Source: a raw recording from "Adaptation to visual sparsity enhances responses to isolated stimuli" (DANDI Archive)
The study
The authors image genetically targeted neurons of the motion-vision pathways in the optic lobe of living, head-fixed flies viewing light and dark patterns. They ask how responses in the ON (brightening) and OFF (darkening) pathways depend on stimulus sparsity, that is, whether contrast changes are rare and isolated or dense.

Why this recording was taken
It is one of many in the collection, which also covers cells such as L1 and Tm1; it was not chosen for what it shows and may be uneventful. A female, 2-7 days old, expresses GCaMP6f (brighter = more calcium) in a subset of direction-selective T4/T5 neurons (SPARC labelling; nSyb-PhiC31, R59E08 SPARC-I-GC6f, R42F06). One optic-lobe plane. Top: background-subtracted fluorescence, fixed contrast. Bottom: change from each pixel's clip median (grey none, white brighter, black dimmer), more smoothed. This is the first minute of 17 min; 4 raw frames are averaged per frame, about 0.31 s apart at the stated 13 frames/s (the file also gives a conflicting 3). Stimuli and their times, scale and orientation are not recorded. Speckle is photon noise; paired black and white edges may be tissue motion, faint stripes stray stimulus light. Motion and bleaching were not further corrected.

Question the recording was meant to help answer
Do the labelled neurons change their calcium during visual stimulation, and if so where, when and in which direction?

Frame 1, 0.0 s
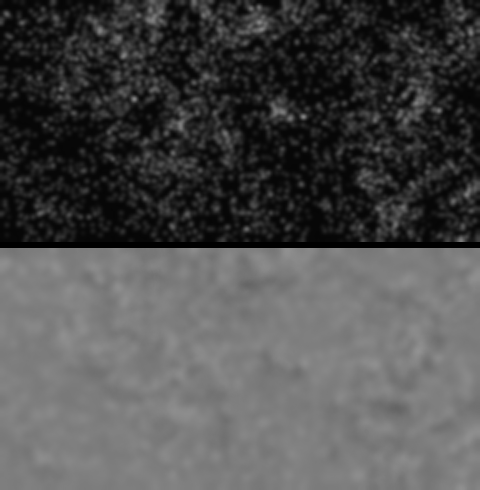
T4 and T5 are the first direction-selective neurons of the fly's motion pathway. From other work, T4 dendrites in the medulla's innermost layer compare brightening signals from neighbouring points in space, while T5 dendrites in the lobula do the same for darkening, fed by cells such as Tm1. Delayed and undelayed inputs, excitatory and inhibitory, combine so that each cell depolarises most to one direction of motion. Depolarisation opens calcium channels, and GCaMP6f reports the calcium with a rise over tens to hundreds of milliseconds and a slower decay. Four subtypes send axons to four lobula plate layers, one per direction. SPARC labels only some of the cells, so single arbors may be separable. The experiment asks how rare versus dense contrast changes drive these cells.

Now the labelled neurites sit close to their typical calcium level for this minute. Their resting fluorescence is dim and patchy, with slightly brighter clumps that are probably arbors or terminals, though the frame cannot say which neuropil or whether they are T4 or T5. The change map is almost uniformly grey; a few faintly darker spots beside clumps could be slightly lower calcium, noise or a small tissue shift. No response is evident, and whether a stimulus is on is unknown.

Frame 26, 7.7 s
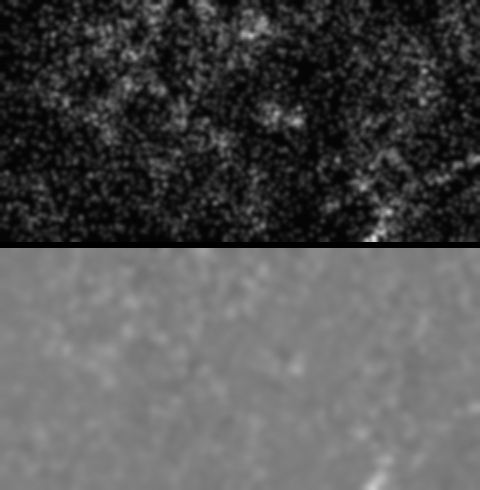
Single labelled T4/T5 neurites now raise their calcium briefly and one at a time, while most of the population stays near baseline. A short, oblique, beaded process brightens along its length at 6.2-6.5 s, after faint flickers from 4.6 s. It dips at 6.8 s, brightens again at 7.1 s and is almost back to its usual level by 7.7 s. By then a different, distant process, cut off by the edge of the plane, has brightened instead. The repeated rises rule out a single noisy sample for the first process. Neither increase has a matching dark edge, so calcium influx is more likely than sideways tissue shift, though movement in depth is not excluded. A weaker rise at the opposite edge at 2.8-3.4 s is doubtful.

T4/T5 cells are known to view small patches of space and to be mapped retinotopically, so separate, staggered transients would fit local motion crossing different receptive fields. The background's photon noise, steady until about 6.8 s, is just starting to rise, possibly from more stray stimulus light. Spontaneous depolarisation could still look the same. The paired clumps near the centre are only slightly brighter, too little to call a response.

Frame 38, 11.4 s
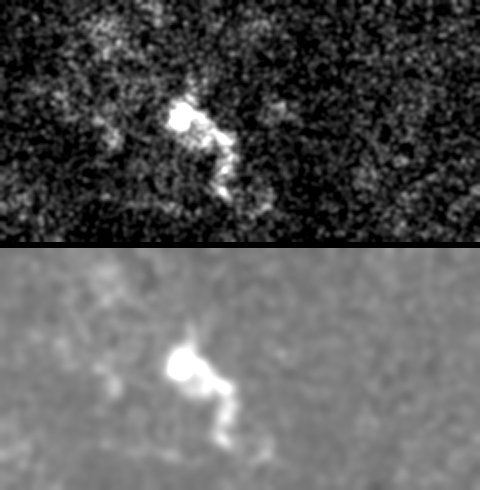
One labelled T4/T5 neuron, or a few tightly overlapping ones, now produces the strongest calcium rise so far. A compact swelling and the bent neurite leading from it, still at rest at 11.1 s, are bright together by 11.4 s with no matching dark edge. This fits depolarisation spreading through a connected process and opening calcium channels along it. The swelling may be a dendritic arbor or an axon terminal.

Just before, at 10.8-11.1 s, the beaded process that responded at 6.2-7.1 s lit up again, about three times more strongly, and it is now fading. The edge process from the last note peaked near 8.3 s and was fading by 8.9 s, so it was not one noisy sample; a separate process at the opposite edge flashed at 8.3 s and soon faded. Little was active at 9.5-10.2 s.

The background's photon noise has nearly doubled since about 7 s while the resting clumps are no brighter. That fits stray light from a brightening display, so this bout probably accompanies a visual change. Neighbours firing in succession could reflect a bright edge crossing adjoining receptive fields, but a few events cannot establish a direction, and spontaneous activity is not excluded. The rest of the population stays near baseline, so the drive is local.

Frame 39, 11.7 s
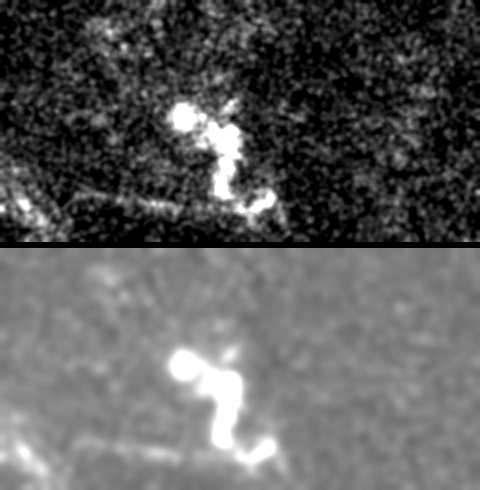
Calcium is now rising in more of the labelled T4/T5 arbor. The swelling stays bright, while the bend and descending neurite strengthen sharply and a hooked piece beyond them, faint at 11.4 s, becomes bright. The neurite just beside the swelling has narrowed and dimmed as the bend brightened, so these parts do not rise and fall together. This favours two or more overlapping cells active in succession over the single neuron I put first. Voltage should cross so short a process in milliseconds, so a lag of about 0.3 s is not conduction; within one cell it would need slower calcium entry or clearance in some compartments.

A thin process running toward the hook, possibly an axon, and separate neurites at the plane's edge have also brightened, without matching dark edges. Several neighbours are therefore active together, as a moving edge or denser contrast could cause, but without stimulus times shared spontaneous input remains possible. Most of the plane is still at baseline.

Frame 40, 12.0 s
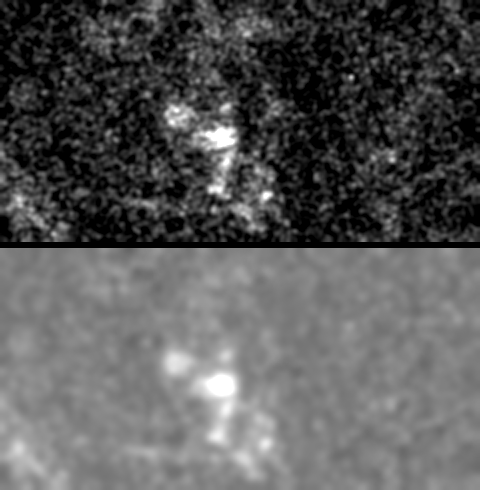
The active T4/T5 neurites lose much of their signal together, within about 0.3 s. The swelling, descending neurite, hook, thin process and edge neurites all dim, while the bend stays brightest. Falling calcium is plausible: once depolarisation ends, channels close and pumps and buffers clear calcium, and GCaMP6f can fade appreciably in a few hundred milliseconds.

The tissue also seems to have moved, however. The swelling, bend and hook tip are all displaced slightly the same way, the hook has broken into a spot and a diffuse strand, and a faint patch appears beside it. A small depth shift could therefore be removing signal by cutting the arbors at another level, so this drop is not a clean measure of calcium decay. It also weakens my earlier use of the 0.3 s differences between parts as evidence for separate cells. The residual signal above rest suggests that calcium remains raised, most clearly at the bend.

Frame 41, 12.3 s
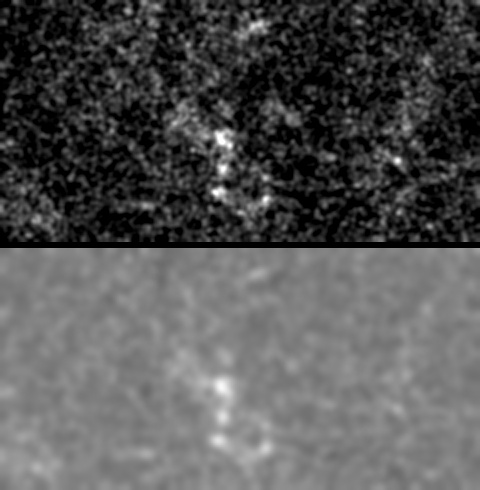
Calcium continues to fall in the active T4/T5 neurites, and it clears unevenly. The swelling, among the first parts to brighten, is now only a diffuse haze just above rest, and the edge neurites have dimmed too. The bend has shrunk to a compact core, while the descending neurite survives as two separate spots. The hook tip has lost about a quarter of its signal, less than the swelling, and the thin process remains faintly raised.

These parts are displaced only slightly, so a second successive drop makes real calcium clearance more likely than at 12.0 s, although a depth shift could still contribute. The spots may be varicosities, where more cytoplasm and indicator per membrane area would make signal brighter and slower to fade, but photon noise can also break up a dim neurite.

The swelling brightening before the bend and fading before it again fits overlapping cells driven in succession, though different clearance rates within one cell could do the same. No clear new response appears elsewhere.

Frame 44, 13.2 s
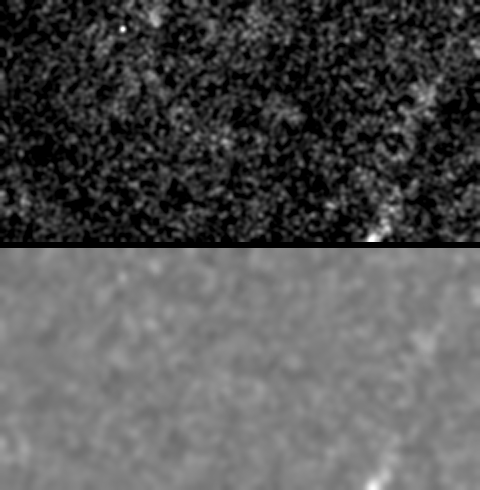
The previously active T4/T5 neurites finish clearing their calcium, while an edge neurite that responded earlier responds again. The hook and descending neurite lose most of their signal by 12.6 s; the bend outlasts them, is faint at 12.9 s and is near rest by 13.2 s. The paired resting clumps remain visible throughout, so a lasting loss of focus is unlikely; calcium extrusion and buffering, with GCaMP6f unbinding, better explain the return to baseline within about 1.5 s of the peak. The hook tip's abrupt fading weakens my suggestion that it was a slow-clearing varicosity. No dark undershoot appears, though dim resting signal would make inhibition hard to see.

Far from that group, the oblique neurite cut off by the plane's edge, active at 7.7-8.9 s, rises faintly at 12.9 s and strongly at 13.2 s, without a matching dark edge. A patch farther along the same side is only slightly brighter. Twice now this neurite has followed the beaded process, by roughly 1.5-2.5 s. Motion reaching first one receptive field and then the other would fit that order, though two repeats could be coincidence. The background's photon noise stopped rising near 12 s, so any brightening of the display was by then largely complete.

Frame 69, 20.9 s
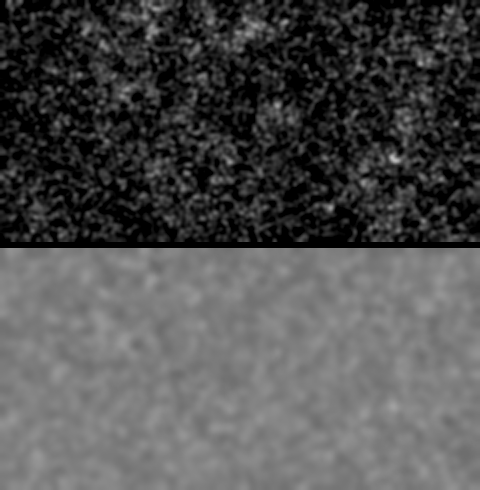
The labelled T4/T5 neurites return to rest and stay quiet. The oblique edge neurite that was responding at 13.2 s has lost its signal by 14.5 s, so its calcium cleared within about 1.3 s, similar to the earlier group. The patch farther along that side also fades. The paired central clumps remain faintly visible, which argues against the plane having drifted off the cells.

From 14.5 to 20.9 s the change map stays close to uniform. Small spots, such as one at 18.5 s and a short process at the plane's edge at 19.7 s, each last a single sample, too brief to call responses.

The clear calcium rises therefore cluster between about 6.2 and 13.5 s. The background's photon noise climbed over nearly the same period and has stayed high and steady since about 12 s. This fits cells that respond while the display changes and fall silent when it holds a bright level, as motion detectors should. A lull in spontaneous activity remains possible. Calcium near rest cannot distinguish missing excitation from active inhibition.

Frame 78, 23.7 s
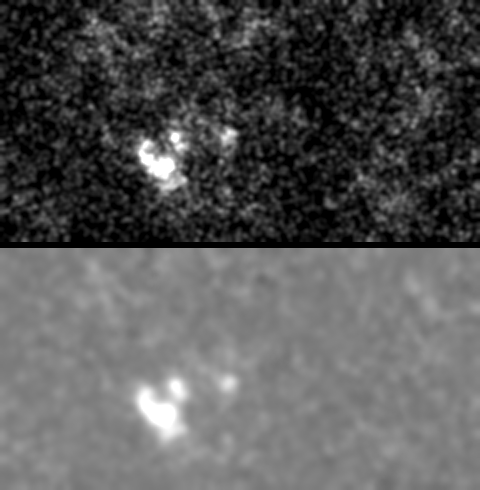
A compact group of labelled T4/T5 neurites now undergoes a large, fast calcium rise, ending the quiet period. Most activity is still near rest at 22.8 s, although a distant patch on the edge neurite's side was faintly raised from 21.2 to 22.8 s. At 23.4 s two neighbouring patches brighten faintly, and by 23.7 s they have become a lobed arbor, bright enough to reach the display limit, and a smaller spot beside it. A more distant spot also brightens, more weakly, on the bend that fired at 11.4-12.6 s.

This abrupt rise without matching dark edges fits strong depolarisation opening calcium channels, with the faint onset marking its start. The paired central clumps show no comparable brightening, so whole-tissue movement does not readily explain it. The lobes could be varicosities of one terminal or branches of a dendrite. The separate spots may belong to the same cell, joined outside the plane, or to neighbours sharing input.

The background's photon noise has been falling since about 21.5 s, which fits a darkening display. The arbor barely responded during the earlier brightening, so it may belong to OFF-selective T5 cells, though motion direction could also explain the difference. Spontaneous bursts remain possible.

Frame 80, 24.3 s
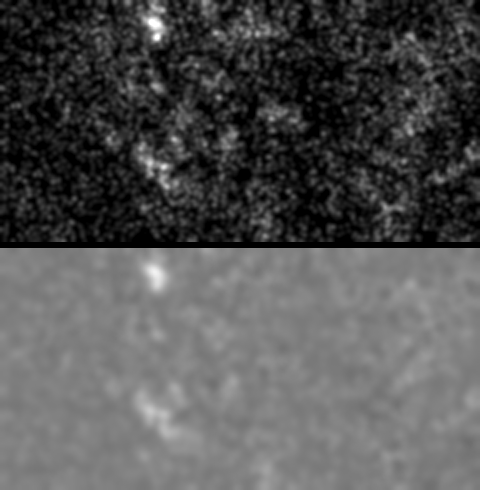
The lobed T4/T5 arbor quickly loses most of its calcium signal, and a different labelled neurite then fires. By 24.0 s the arbor has dropped from the display limit to a modest glow; by 24.3 s it is dimmer still, but above rest. The steep early fall, understated because the peak was clipped, followed by a slower tail suggests that the drive was brief: calcium entry stopped, and buffering and extrusion took over while GCaMP6f unbound. The arbor keeps its place and outline, so this is a cleaner decay than the one at 12.0 s, although a depth shift is not excluded. The neighbouring and more distant spots fade alongside it, which fits one cell or shared input.

At 24.3 s two adjoining spots near the plane's edge, at rest at 24.0 s, brighten abruptly without a dark partner. They may be varicosities of one neurite, and they lie where a process flashed at 8.3 s. That flash came as the background was brightening and this one comes as it darkens, so the site may hold both an ON-driven and an OFF-driven cell. Local drive reaching separate receptive fields in turn would fit, but one sample cannot show how long this response lasts.

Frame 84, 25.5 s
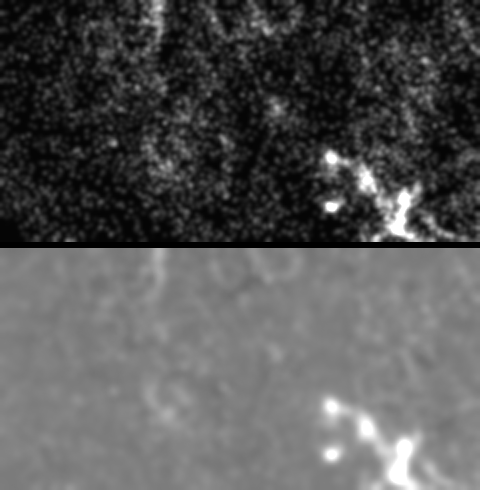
Calcium activity passes from one T4/T5 neurite to a larger group elsewhere. The spots that lit up at 24.3 s strengthen by 24.6 s, merge into one elongated process by 24.9 s, then fade to a faint strand by 25.5 s. This supports a single neurite, active for about a second. The lobed arbor's slow tail, slightly raised again at 24.9 s, has nearly cleared.

Far away, the edge neurite that responded at 8 and 13 s brightens at 24.6 s as a curved process and holds through 24.9 s. At 25.2 s its branch point, a beaded side process and a separate spot rise, and by 25.5 s all are intense and another thin process has joined. The beads stayed dark when the neurite fired before. That, and a lag of over half a second, too slow for voltage spread within one short arbor, favours neighbouring cells recruited in turn, as a moving edge could do; slower calcium entry in the beads is an alternative. The background light is still falling, so the beads could belong to an OFF-driven cell beside one driven by brightening. The central paired clumps look more like one spot at 25.5 s, so a depth shift may exaggerate the last step, but the beads were already rising.

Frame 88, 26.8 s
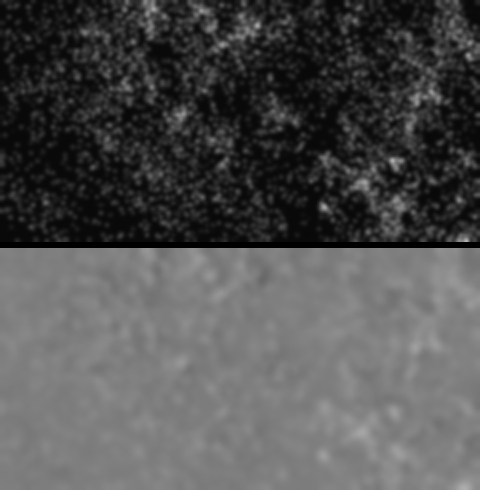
The recruited T4/T5 group now clears its calcium nearly in step, and no clear new response replaces it. At 25.8 s the branch point and beaded side process are still bright, while the separate spot and the finest branches have begun to fade. Everything dims by 26.2 s, and by 26.8 s only a faint trace above rest remains. The branches largely keep their positions as they fade, so falling calcium is more likely than tissue shift. With the drive ended, calcium entry probably stopped, and buffering, extrusion and GCaMP6f unbinding set the decline of about a second. Clipping hides how early the brightest parts began to fall.

This shared decay weakens my earlier preference for neighbours recruited in turn: a passing edge should also have released the first-active neurite first. One branched cell with slower calcium entry in its beads, or neighbours whose input ended together, now fits about as well. The background's photon noise reaches its low starting level at 26.5-26.8 s, just as the responses end, which favours visual drive that stopped when the display stopped changing.

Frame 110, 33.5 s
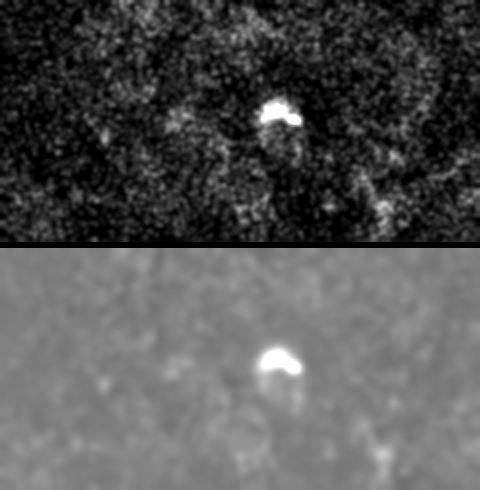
The paired central clumps, which I had used only as a resting landmark, now take up a large calcium load, so they belong to a responsive T4/T5 cell or closely overlapping cells. They stay near rest through 32.9 s, rise faintly at 33.2 s, and by 33.5 s both lobes reach the display limit together, keeping their resting outline and casting no dark edge. Depolarisation opening calcium channels explains this far better than tissue movement. Two fainter strands below may be thinner branches of the same arbor, or out-of-focus glow.

The population was quiet from 28.0 to 31.4 s, with the background light low and steady. From 32 s the background brightens again, and weaker responses come first. The swelling and hook that fired near 11.5 s rise modestly, the swelling peaking at 32.9 s, and the edge neurite is active from 32.6 to 33.2 s. All three are fading at 33.5 s, as the central clumps fire. These sites therefore respond to a second brightening, but the swelling far more weakly than to the first, which could mean a less preferred direction or a different edge position. Local motion crossing successive receptive fields would fit.

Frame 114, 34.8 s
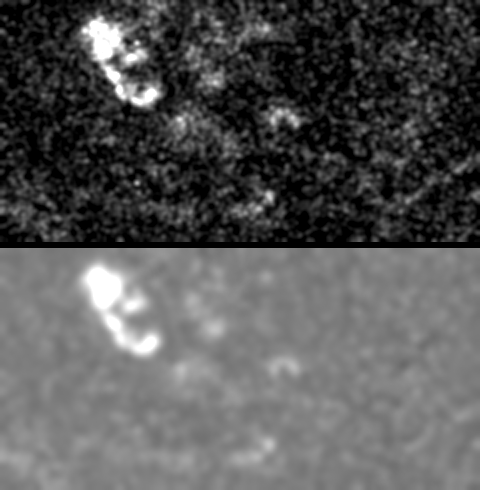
A third group of labelled T4/T5 neurites now fires as the central cell finishes its response. The central arbor's calcium signal spreads further at 33.8 s, starts to shrink by 34.2 s, falls steeply by 34.5 s and is just above rest at 34.8 s, as expected once calcium entry stops and extrusion dominates. The strands below it become distinct and then fade alongside it, so they are more likely its finer branches than glow.

Between these two sites, a pair of patches rises at 34.2 s, persists at 34.5 s, then fades. By 34.8 s a large clump, its beaded neurite and hooked end are all intense, with no clear rise at 34.5 s. Such joint onset suggests one connected arbor, and its beads may be presynaptic varicosities.

Activity thus steps across the plane in spatial order, from the edge neurite at 32.6 s through the centre to this arbor. The background is still brightening, so a bright edge crossing retinotopic neighbours could do this. The order is not clean, however: the hook from 11.7 s rises again at 34.5-34.8 s and the nearby swelling weakly at 34.8 s, so other cells are driven at the same time. One sequence could still be chance.

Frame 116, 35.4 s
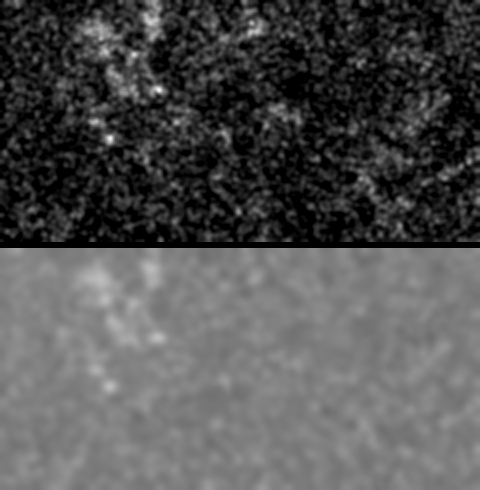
The third T4/T5 arbor drops its calcium almost as abruptly as it gained it. Its clump, beaded neurite and hook fall together from the display limit to a moderate glow by 35.1 s and a faint trace by 35.4 s, with only the hook tip still a distinct spot. This shared decline supports one connected arbor, or cells sharing a drive that ended quickly, leaving extrusion, buffering and GCaMP6f unbinding to lower the signal. The hook tip shifts slightly and the neurite looks more diffuse, so a small tissue movement may exaggerate the fall and the unevenness of what remains.

Two small spots beside this arbor appear at 35.1 s and are clearer at 35.4 s, as is a short process entering from the nearby plane edge. They may be weakly driven neighbours, or parts of arbors brought into focus. Neither clearly extends the spatial order from the central cell, so the case for one sweeping edge is no stronger.

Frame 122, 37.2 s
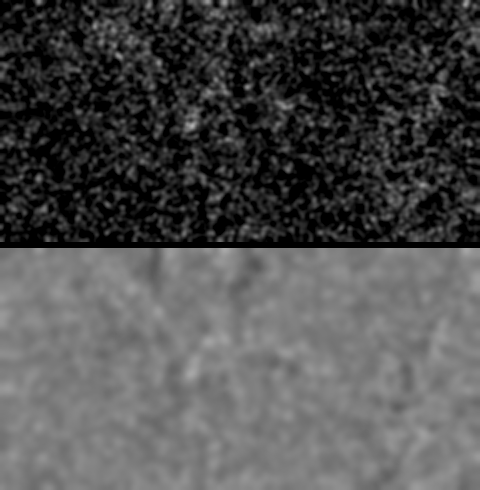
The third T4/T5 arbor finishes clearing its calcium, and the labelled population falls quiet. Its residual glow and the two small spots beside it are nearly gone by 35.7 s and near rest by 36.0 s, so any drive to those spots was weak and lasted well under a second. Their fading together fits either one cell's side branches or neighbours sharing input. A spot on the far side at 36.0 s lasts one sample, too little to call a response.

From 36.9 s the tissue moves. By 37.2 s several resting neurites, including the central clumps, have dark marks at their usual positions and faint brightening displaced to the same side. This is a lateral shift, perhaps from brain or muscle movement, so the dark marks are not evidence of inhibition, and the modest bright patch near the centre is more likely a displaced resting neurite than a calcium rise. Whether motion stimulation also paused is unknown.

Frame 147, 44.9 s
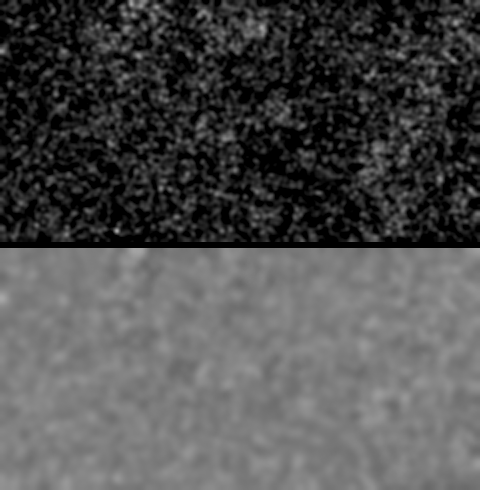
The labelled T4/T5 population stays at rest, with no convincing calcium rise from 38.5 to 44.9 s. The dark marks left by the tissue shift persist, with some wavering, until about 39.1 s and have mostly gone by 41.2 s, as the resting structures return to place, which supports reading them as movement rather than inhibition. The central clumps are dimly visible again near their usual place at 41.2 s, so the plane still contains cells that responded earlier. Pinpoint flashes at 38.5 and 43.7 s each last a single sample and are too small and brief to treat as neurite responses.

This is the third long lull, after those around 14-23 s and 28-31 s, so activity comes in bouts. The background's photon noise is high and steady through this lull, as through most of the first, and was low and steady through the second. The cells are therefore silent at either light level and active while it changes, as expected of neurons that signal moving contrast rather than brightness. Clustered spontaneous depolarisation could mimic this, but it would have to coincide with the light changes by chance.

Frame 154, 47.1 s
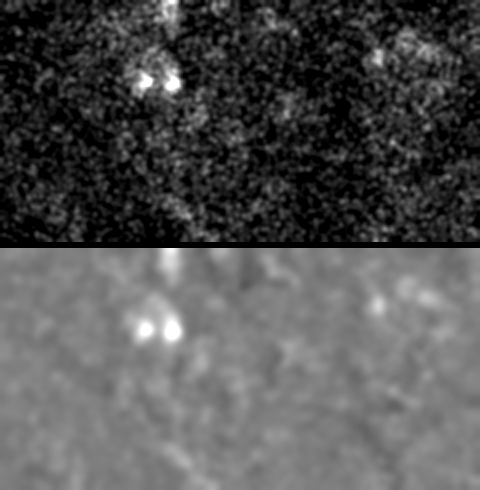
Another bout of T4/T5 activity ends the lull, with calcium rising first at one site and then at a second, distant one. The population is still near rest through 46.5 s. At 46.8 s two neighbouring spots and a process entering from the nearby plane edge brighten faintly. By 47.1 s both spots reach the display limit, and a fainter arch of signal joins them. The shared rise and the arch suggest two swellings of one arbor, perhaps varicosities or thick branches, with depolarisation opening calcium channels in both. The edge process may be a neighbour sharing the drive, or part of the same cell.

The far group rises more modestly, only at 47.1 s. The background's photon noise has been falling since about 45.5 s, so a darkening display probably drives this bout, as it may have at 23.7 s; spontaneous firing is less likely but not excluded.

The tissue is displaced sideways at 47.1 s, by about a fortieth of the plane's width, and the central clumps have moved with it. The bright spots sit beside two dim resting clumps by this same displacement. Movement explains their position but not their brightness, which far exceeds any resting clump. The weak oblique strand far below them may be only a displaced resting neurite.

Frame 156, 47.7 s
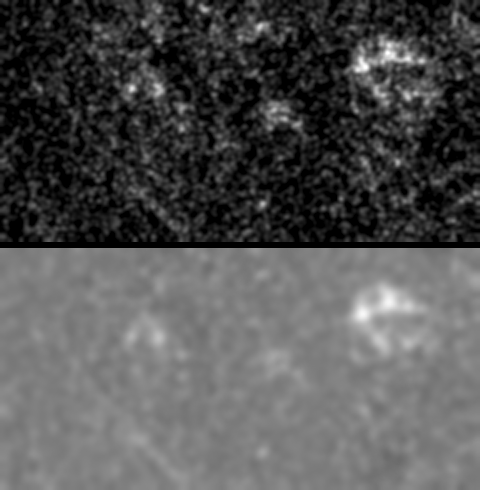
The T4/T5 arbor that fired first loses its calcium while the distant group builds to its peak, so activity hands over between the two sites. The bright pair drops steeply by 47.4 s and keeps only a faint arch joining two dim spots at 47.7 s; the process at the plane's edge clears faster. Meanwhile the far patches strengthen into a continuous arch at 47.4 s, and lower branches join by 47.7 s to outline a ring. One branched arbor, or overlapping neighbours, could have calcium entering over more than half a second.

Both sites shift together between 47.4 and 47.7 s, as do the central clumps, whose displaced dark marks then vanish. The tissue has therefore probably returned to its usual position. The clumps' small residual rise is not a clear response. Opposite changes at the two sites cannot come from sideways movement alone. The weak oblique strand persists through the shift, so it may be a real, weakly active neurite.

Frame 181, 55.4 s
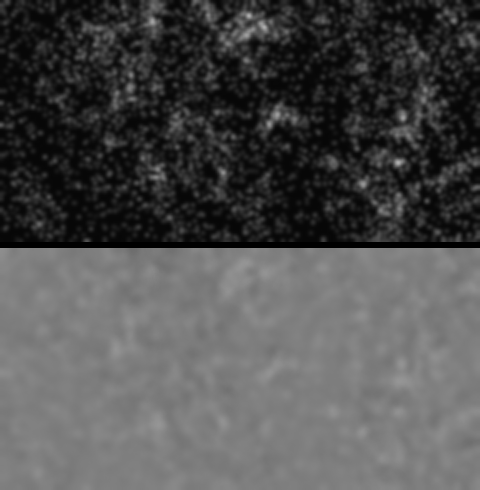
The bout of T4/T5 activity recruits more sites, then ends, and calcium returns to rest across the plane. A hooked process at the plane's edge, beside a dim resting clump, rises at 48.6 s and reaches its peak at 48.9 s without a dark partner, so strong depolarisation probably opened its calcium channels. The edge process that was active at 24.3-25.2 s flashes again at 48.6 s. The ring-shaped arbor is still bright then, increasingly along its upper and near-side branches, and a thin strand beyond it is active from 48.9 s, perhaps its own neurite or a neighbour's.

By 50.2 s the ring is only a haze and the hook a modest glow; both are near rest by about 51 s. The ring stays raised without a break from 47.1 to 50.2 s, above half its peak for about 2 s, longer than most earlier responses. Prolonged drive would explain this, as would slow clearance or branches of several cells driven in turn. A spot in the far corner is weakly raised at 50.5-52.0 s.

From about 52 to 55.4 s no further response appears. Resting neurites remain visible, so the lull is probably not loss of focus. The background's photon noise reached its low, steady level at about 51 s, so the lull fits a display that had finished darkening.

